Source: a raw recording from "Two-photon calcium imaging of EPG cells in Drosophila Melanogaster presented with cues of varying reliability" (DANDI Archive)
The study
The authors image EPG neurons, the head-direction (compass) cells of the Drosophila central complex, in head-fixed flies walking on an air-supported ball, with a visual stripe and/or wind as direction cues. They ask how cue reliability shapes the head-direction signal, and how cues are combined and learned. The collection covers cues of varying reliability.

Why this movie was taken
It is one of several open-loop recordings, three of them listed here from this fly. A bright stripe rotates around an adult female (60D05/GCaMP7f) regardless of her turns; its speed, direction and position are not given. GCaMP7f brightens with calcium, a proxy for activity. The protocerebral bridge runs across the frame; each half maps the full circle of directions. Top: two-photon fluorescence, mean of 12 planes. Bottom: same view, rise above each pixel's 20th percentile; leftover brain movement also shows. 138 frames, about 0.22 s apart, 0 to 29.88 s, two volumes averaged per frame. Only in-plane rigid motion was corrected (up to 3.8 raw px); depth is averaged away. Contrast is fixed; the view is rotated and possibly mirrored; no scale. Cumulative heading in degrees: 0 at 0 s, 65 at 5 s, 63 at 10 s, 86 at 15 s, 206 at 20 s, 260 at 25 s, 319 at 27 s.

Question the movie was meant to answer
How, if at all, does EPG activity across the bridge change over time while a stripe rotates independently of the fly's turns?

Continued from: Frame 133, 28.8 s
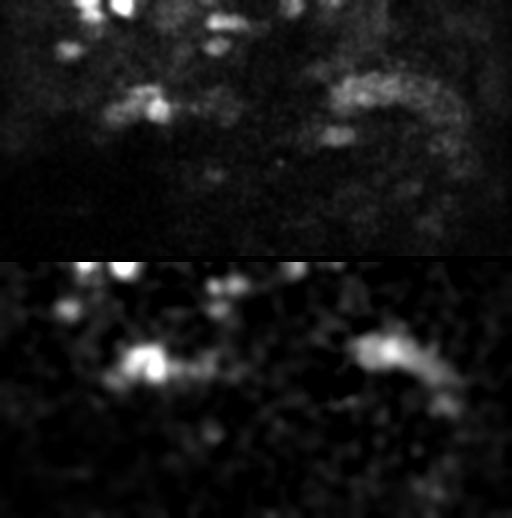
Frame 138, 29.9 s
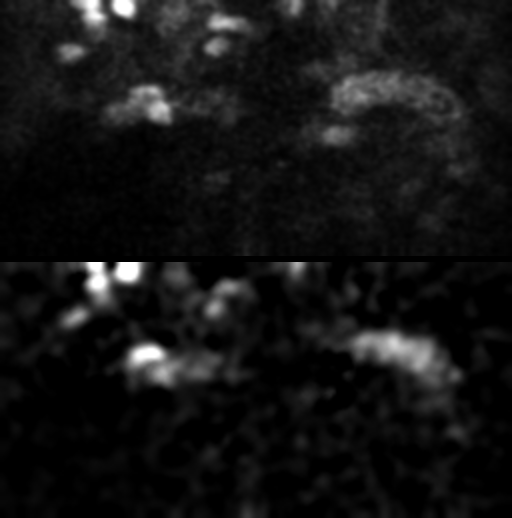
The EPG bump persists on the arch and may creep a little toward the lateral limb, but the brain also moves now. In the full-arch half, the mid-arch peak broadens into a plateau by 29.0 to 29.2 s, strengthens again at 29.4 s and leans toward the shoulder of the lateral limb, while the spot below the medial arch stays quiet. In the opposite half, the lateral tail falls below baseline by 29.2 to 29.4 s and a fluctuating band toward the midline persists. The shifts match, as expected of one bump.

From 29.0 s, however, tissue outside the bridge slides sideways and changes, by about as much as at 1 to 2 s, when the opposite half lost its lateral tail in the same way. The sideways part is too small to create the arch's plateau, but an accompanying depth shift could, so the creep has low confidence.

Across the movie, the bump leaves and refills the arch about every 1.9 s, fifteen or so times, at the pace at which another fly's bump circled under an open-loop stripe while it stood still. That makes stripe-following likely, with a slower shift that tends to go with the fly's own turns. Confirming it needs the stripe's position.

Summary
EPG neurons hold the fly's heading as one activity bump, carried in the bridge as a matched peak in each half. In other work, recurrent excitation and inhibition maintain it, PEN input shifts it with turns [PMC5440168], and ring neurons tie it to visual cues through inhibitory synapses [PMC12724720].

Here activity changes on two timescales. Slowly, it moved from the lateral limb of the full-arch half to its medial end (0.2 to 9.2 s), back to mid-arch (9.4 to 12.2 s), medially again (13.3 s), and by 20.1 s it straddled the wrap-around between medial spot and lateral tip. Faster, it left and refilled the arch about every 1.9 s, most clearly after 13 s, with losses near 13.3, 14.8, 16.6, 19.0, 21.0, 22.5, 24.4 and 26.2 s, while the medial spot usually brightened. The first frame is a start-up artefact. The brain also settled over 0 to 4 s, jumped at 16.6 s and slid after 29.0 s; the other losses come with steady surrounding tissue.

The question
Mostly yes. EPG activity changes rhythmically, probably because the bump follows the stripe. A 1.88 s period explains 69% of the arch's variation after 13 s and about half before, against at most 13% in tissue outside the bridge. Another fly's bump circled every 1.9 s under an open-loop stripe, including while it stood still. If one lap is one stripe turn, the stripe moves at about 190 degrees per second. The sweep runs from lateral limb to medial arch, then spot, then lateral tip; the tip leads mid-arch by about 0.14 s, and the spot is half a cycle away. The 25.5 to 27.0 s frames show it best. Stripe position is not recorded, so following is inferred from timing.

The slow shift tends to go with the fly's turns: medially as heading rose (0 to 103 degrees by 8 s), back as it fell (to 41 at 12 s), medially again as it rose (78 at 13 s, 206 at 20 s). The correlation is 0.84 over 1 to 27 s, but it rests on only a few turns.

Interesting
1. Stripe and turns may act together: the stripe could sweep the bump on each lap while turning shifts where it dwells. Confidence is moderate for the stripe rhythm and low to moderate for the turn effect. Regressing bump velocity on stripe and turning velocity, here and in darkness, would test this; silencing ring or PEN neurons should remove one component each.

2. The spot below the medial arch is probably a medial part of the bridge. It rises as the arch falls in all three recordings of this fly, and joins the lateral tip and the opposite medial band at the wrap-around (20.1 s). Confidence is moderate, because depth is averaged. Unprojected planes with a calcium-insensitive red marker would settle it.

3. The rhythm reaches the arch from early on, but a matching rhythm in the spot is clear only after 13 s. The bump may at first be pulled back and forth by the stripe, then carried fully around, as if the stripe gained influence. Confidence is low. Comparing early and late laps with known stripe position, across speeds, would show whether visual anchoring strengthens.

